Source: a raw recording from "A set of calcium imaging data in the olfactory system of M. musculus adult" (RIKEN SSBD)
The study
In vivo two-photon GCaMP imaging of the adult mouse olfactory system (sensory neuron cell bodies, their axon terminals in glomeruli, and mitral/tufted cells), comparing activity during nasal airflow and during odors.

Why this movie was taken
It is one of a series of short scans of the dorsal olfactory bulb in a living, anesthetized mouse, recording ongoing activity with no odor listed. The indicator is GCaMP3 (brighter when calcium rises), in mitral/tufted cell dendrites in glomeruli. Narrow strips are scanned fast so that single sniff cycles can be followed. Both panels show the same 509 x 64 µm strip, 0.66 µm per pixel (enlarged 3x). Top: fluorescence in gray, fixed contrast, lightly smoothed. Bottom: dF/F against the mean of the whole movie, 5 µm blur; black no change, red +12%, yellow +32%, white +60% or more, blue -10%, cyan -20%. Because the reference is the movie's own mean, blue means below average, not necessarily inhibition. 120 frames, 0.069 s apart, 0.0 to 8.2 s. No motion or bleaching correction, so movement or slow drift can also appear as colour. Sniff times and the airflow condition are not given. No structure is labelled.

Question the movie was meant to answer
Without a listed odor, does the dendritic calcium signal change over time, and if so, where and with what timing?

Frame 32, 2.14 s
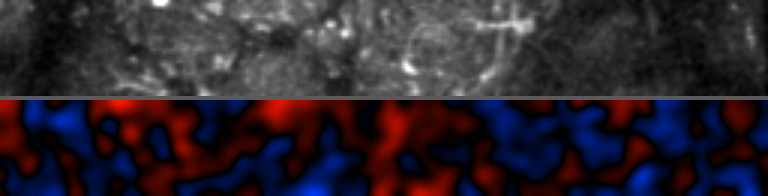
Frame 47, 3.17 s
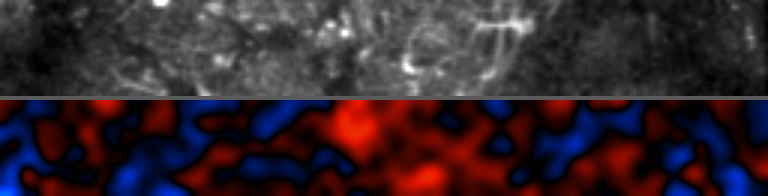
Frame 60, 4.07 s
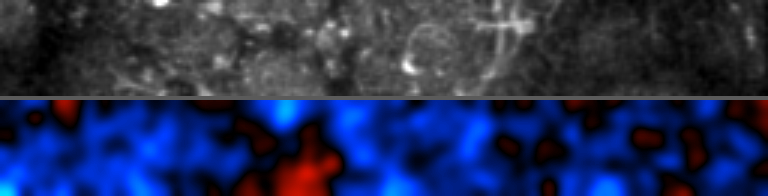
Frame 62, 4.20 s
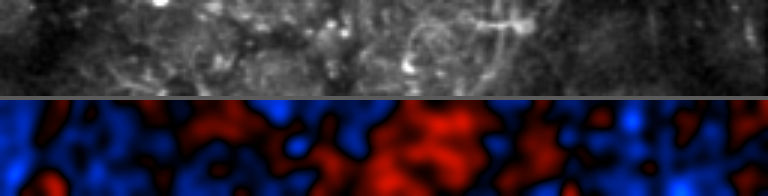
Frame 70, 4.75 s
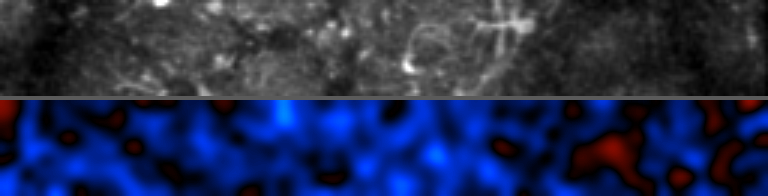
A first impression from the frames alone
One small site alternates between long high and long low periods. The notes describe the high periods (about 1.45 to 2.14 s and 6.20 to 7.44 s) but not their counterpart. In the displayed frames from 3.03 to 5.17 s the same site is repeatedly among the lowest in the strip, about 10 to 20% below the movie mean (3.03, 3.72, 4.07, 4.41, 4.75, 5.10 and 5.17 s). It is low again at 8.20 s. So the site shows seconds-long states, with faster pulses on the second high period. A mean raised by the high periods makes the lows look deeper, so they need not be inhibition. External tufted cells are known to burst intrinsically; a small tuft or cell changing state is a guess. Slow drift of a bright structure across the strip edge is the main rival.

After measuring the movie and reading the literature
Two slow local brightenings, not two alternating states
One small patch in the smell centre of an anesthetized mouse brightened twice, for about one and two seconds, with no listed odor, and its "low periods" are close to its resting brightness rather than a second state.

First, what could not be tested: no calcium-insensitive channel, respiration trace, drug or wider field exists, so a depth shift of this one structure, its cell type and its cause remain open. The case is two events at one site in one 8.2 s movie.

In the anesthetized mouse bulb, mitral and tufted cells fire without odor, and their tufts share glomeruli. The first reader saw a small site alternate between long high and low periods. I asked whether the change is real, and whether the low is a state of its own.

The change is real in the images. All 7 tested low frames put the site in the lowest 5% of the strip, and the event peaks above the 98th percentile. It rises 44% and 61% above its low period while none of 206 nearby patches rises more than 13%. The events last about 0.7 and 1.8 s above half maximum. The gray panel shows it without the mean reference, so averaging did not create it.

Lateral drift is a poor explanation. The site does correlate with local vertical shift (0.54), but no window excluding the site beats chance (0 of 8 tests). Measured movement predicts about 1.3% change where 73% is seen, and three pixels gives only 3-6%. Small injected shifts were under-measured, but not enough to matter. Strip focus did not track the site.

The "two states" reading is weak. The level before the first event is only 2-7% above the low period, depending on the reference. Two of five references, including none at all, put it reliably above; three do not. A small real drop is therefore possible, but the low is close to rest. Part of its apparent depth comes from a mean raised by the events. Two Gaussians fit better than one, but events on a baseline would do the same. Faster pulses did not exceed those of matched regions.

Repetition is limited. Both testable strips have sites with shorter rises of at least 0.8 s, but neither has one of 1 s or more. A left-edge process in this movie is also slow; its second rise resembles the site's, but the overall match is below chance level.

The best explanation, by inference, is spontaneous activity in mitral/tufted dendrites, smoothed by GCaMP3. A single cell is not shown, because the flanks share fast fluctuations with the core no more than with the strip. The nearest paper opened reports fluctuating ongoing activity in single cells of anesthetized mice (PMC6597857). Spontaneous mitral bursting is known in slices and, over minutes, in rats. One dye study saw no spontaneous neuropil transients except with deep breaths. The source paper was not available. What remains new is one modest example.

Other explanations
1. Lateral drift across the edge: unlikely (<3%). Against my reading, the site correlates with local vertical shift (r 0.54) and shifts explain 20-35% of its variance. In windows that exclude the site r is 0.19 to 0.57, below the circular-shift 95% level in 8 of 8 tests, and shifts change by no more than about 0.1 px between low period and either event. Moving the mean image by measured shifts predicts 1.3% against 73% seen; 3 px gives 3-6%. Injected 0.5, 1, 2 px shifts were recovered as about 0.3, 0.65, 1.8, so small shifts are underestimated.
2. Focus change or a local moving object: about 10%. Strip sharpness is uncorrelated (r 0.00) and 0 of 206 nearby patches rise comparably. A depth shift of only this structure is untestable here.
3. True two-state bistability: about 8%; the better two-Gaussian fit is for it, graded slopes and only two events are against it.
4. Inhibition in the low period: about 5%; the raw 7% drop is for it, its dependence on the normaliser is against it.
5. Shared slow influence with the left-edge process: second-half r 0.69, first-half -0.04, overall smoothed r 0.46 against a circular-shift 95% level of 0.59. Not supported, not excluded.

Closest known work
Nearest: PMC6597857 (opened, passages): GCaMP6f imaging of mitral and tufted cells in anesthetized mice; ongoing activity of individual cells could fluctuate over a trial. Differs: inhalation-linked analysis, artificial inhalation, mostly odor. Left as new: only the time course of two events at one site without a listed odor.
PMC4254087 (opened, passages): anesthetized rat mitral cells burst spontaneously, asynchronously even between neighbours. Differs: spikes, bursts of about 50-300 s.
PMC8982644 (opened, passages): rat slice mitral cells fire spontaneous bursts separated by silence. Differs: slice spikes.
PMC3166066 (opened, passages): spontaneous bulb firing survives nerve block; cites external tufted bursting at about 3.3 bursts/s, faster than these events.
PMC3578271 (opened, passages): against my reading, no spontaneous glomerular neuropil transients except with deep breaths, though about 90% of odor-responsive juxtaglomerular cells fire without odor. Differs: bolus-loaded dye.
PMC3610170 (opened, passages): mitral/tufted imaging, anesthetized vs awake; no such event in passages read.
PMC11275187 (not opened, abstract): slice mitral cells switch firing pattern spontaneously.

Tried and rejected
Edge drift (forward model, injected shifts, windows excluding the site), strip defocus, saturation (none at the site), repeated frames (none), faster pulses, clear inhibition, coupling to the left-edge process (below null), finding the strip in _78 (no match). Spectra: 2.9 Hz is the strongest high-passed peak for whole strip, ring and site alike; origin unknown, not site-specific. One script gave no output and was rerun as a check. A noisy dark site in _27 at (8,712) was discarded.
PROCESSING: the display reference (movie mean) makes the lows look deep, so it does create part of the 'low state'. Blur enlarges the site. Neither creates the rises, which are in the gray panel without a mean reference. That panel is itself 8-bit, smoothed and enlarged; gamma was inverted, detector offset was not subtracted, so percentages are approximate. A single optical plane and a strip edge cut the structure.

